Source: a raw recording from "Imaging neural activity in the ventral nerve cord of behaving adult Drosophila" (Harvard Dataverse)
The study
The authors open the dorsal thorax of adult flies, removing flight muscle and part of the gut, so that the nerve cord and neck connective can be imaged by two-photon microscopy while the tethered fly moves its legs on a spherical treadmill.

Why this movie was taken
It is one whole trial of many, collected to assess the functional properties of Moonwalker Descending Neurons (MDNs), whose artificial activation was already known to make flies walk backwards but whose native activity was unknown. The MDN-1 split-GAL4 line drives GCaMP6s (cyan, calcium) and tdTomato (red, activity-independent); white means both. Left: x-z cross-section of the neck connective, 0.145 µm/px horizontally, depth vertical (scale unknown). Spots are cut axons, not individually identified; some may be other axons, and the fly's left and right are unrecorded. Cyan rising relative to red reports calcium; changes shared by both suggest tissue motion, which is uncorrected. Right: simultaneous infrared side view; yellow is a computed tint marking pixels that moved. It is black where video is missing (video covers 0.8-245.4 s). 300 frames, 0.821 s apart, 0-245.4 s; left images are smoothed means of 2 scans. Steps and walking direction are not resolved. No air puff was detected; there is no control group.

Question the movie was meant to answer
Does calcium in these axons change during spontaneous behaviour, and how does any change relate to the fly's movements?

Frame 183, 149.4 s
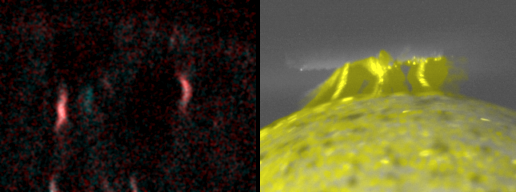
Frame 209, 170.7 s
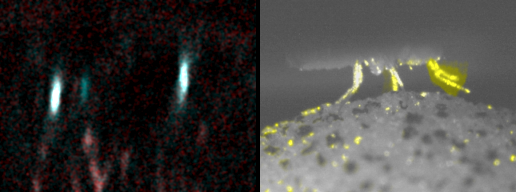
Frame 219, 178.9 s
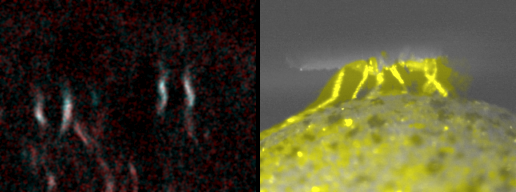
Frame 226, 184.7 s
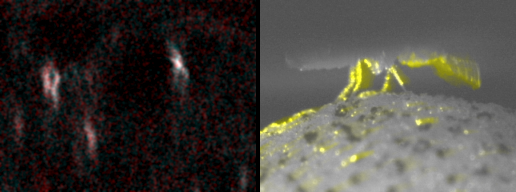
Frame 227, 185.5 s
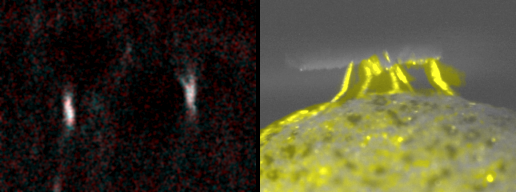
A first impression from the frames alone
Calcium stays high for about 4 s while the treadmill holds almost the same position. Frames: at 170.7 and 174.8 s the same dark patches and horseshoe mark on the ball sit at nearly the same place in the close-up, so net rotation over about 4 s is close to zero. Both main axons remain GCaMP-rich at both times, and deeper axons stay tdTomato-weighted. Known: GCaMP6s fades over roughly a second or more, so some persistence is expected. Inference: backward steps during this window, which my notes kept as a unifying explanation, would have to cancel out or not turn the ball. The drive may accompany halting, holding posture or preparing to retreat, without stepping. The limbs sweeping at one end are an alternative correlate.

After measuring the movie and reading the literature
Backward-walking neurons stay active while flies stand still
In 3 of the 4 longest pauses we could measure, in two flies, nerve fibres linked to backward walking kept a raised calcium signal for about 8-9 seconds while the fly stood on a nearly still ball, but a third fly did not show this.

A fly on a ball stops at about 170.7 s and stays for about 8 s. The two brightest axons in its neck, labelled by a driver for neurons that command backward walking, are then rich in calcium. Is this drive without stepping, or a slow indicator?

Untestable here: walking direction, leg force and axon identity. So the meaning of the signal is not established.

What is seen is longer than first stated. Moving pixels cover 0-6% of the ball in frames 209-218; its texture drifts slightly and slips once by about 7 pixels. In unclipped pixels the ratio jumps from 0.53 (frame 205) to 1.61 (frame 208), while the fly is still moving, stays at 1.39-1.53 up to frame 213, then sags to 0.93. A 3.4 s decay predicts 0.67 at frame 214, or 1.02 with a lenient base and peak; 1.25 is seen. But one fall in another fly fits 6.3 s, and with every setting lenient that would cover the main event. Alone, it is suggestive.

The stronger evidence is fly1_1300. In frames 177-187, 9 s with no leg movement, the ratio goes from 1.82 to 2.15 with stable red, where decay predicts 0.53; frames 264-273 go from 1.44 to 1.94, although the ball creeps and the second axon dips first. Neither axon decays; only one climbs clearly in both stops.

In all, 3 of 4 stops of at least 8 s, in 2 of 3 flies, stay high. The fourth, fly1's opening stop, is mostly low. In fly3, 8 of 9 stops end below the decay prediction, all with the front legs sweeping. That suggests sweeping matters, but it is confounded with fly, and the main movie does not show it: sweeping frames there even have the higher mean (1.20 versus 1.08). Stops coincide with high calcium beyond shifted controls in both fly2 movies, not in fly3, and in fly1 only after dropping its first stop.

Could processing produce this? Each image is a mean of 2 scans over 0.82 s, which cannot stretch a signal to 8 s. Tissue motion in an x-z section affects both colours, and the ratio reduces this; display clipping lowers rather than raises the ratio. I worked from rendered movies, not raw intensities or full video, so small ball or leg movements could be missed.

The nearest paper opened, the source itself, links MDN onsets to brief backward walking. What remains new is persistence without visible stepping, which its Fig. 4c might show. The archive's raw video and ball velocities for all MDN trials would settle it.

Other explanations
1) Slow GCaMP6s decay after a burst at 207-208: cannot produce fly1's sustained signal; for the main event disfavoured but allowed if base, peak and tau are all at their most lenient. About 20% as the whole account of the main event.
2) Isometric pushing or attempted backward steps: no visible leg motion in fly1 177-187, but force was not measured. The source says dMANs fire when flies push down with all six legs. About 30% as the content of the drive.
3) Front-leg sweeping lowers MDN activity: 32 stopped frames with front-leg movement fall at -0.120/s (84% falling), 53 quiet ones are flat at +0.005/s (51%). AGAINST: 27 of 32 come from fly3 and 42 of 53 from fly1; within the main movie it is not distinguishable (-0.094 +/- 0.055, n=5, 60% falling, versus -0.017 +/- 0.035, n=8, 75% falling), and stopped frames with front-leg movement have the HIGHER mean ratio there (1.20 versus 1.08); frames 209-210 are high with sweeping. A lead only, confounded with fly.
4) Sweeping causes high calcium: contradicted by fly3 and by quiet stops. About 5%.
5) Motion, focus, clipping, averaging: see full report; about 3%.
6) Chance overlap: circular-shift p below 1/289 in this movie, 0.014 in 1443 (same fly), 0.104 in fly1 (0.007 only after a post hoc exclusion of its first stop), 0.758 in fly3. Not shown across flies.

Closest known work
Nearest: PMC6197219 (opened): same collection; same bilateral correlation and calcium rise tied to backward walking. Left as new: calcium that persists for 8-9 s without visible stepping. 
PMC9605690 (opened in passages): population DN recording, most encode walking, about 15% head grooming, very few resting; backward walking not analysed because scarce; MDN not singled out in passages read. 
PMC11446846 (opened at MDN passages): MDN as a backward walk neuron, activation with halt neurons; no MDN recording during halts seen. 
PMC7710706 (opened in passages): MDN activated, downstream circuits imaged; no native MDN activity seen. 
PMC13001486 (opened in passages): MDN synchrony through gap junctions (abstract); agrees with the two axons rising together. 
PMC6097840 (not opened; abstract only): larval MDNs activate backward and inhibit forward locomotion.

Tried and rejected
Clipped-pixel ratio was replaced by unclipped pixels. Texture tracking fails during walking, so direction before and after the stop is unknown. 'Stopping in general raises calcium' was rejected: fly3 shows no association and fly1's first stop is mostly low. 'Grooming lowers calcium' was demoted to a lead, because it is confounded with fly and not seen within the main movie. 'The ratio climbs in both axons while nothing moves' was narrowed after a check. My earlier statement that 3.4 s was the slowest fitted decay no longer holds: fly1 gave 3.9 and 6.3 s. 'Ends above the decay prediction' holds for 7 of 7 stops of at least 3 frames in fly2 and fly1, but it is an easy test: fly1's low first stop passes it, and the 2.5 s stops pass by little (0.96 versus 0.90 with the median base). One decay fit (160-163) had no peak and was meaningless. Deep axons are not a clean control.

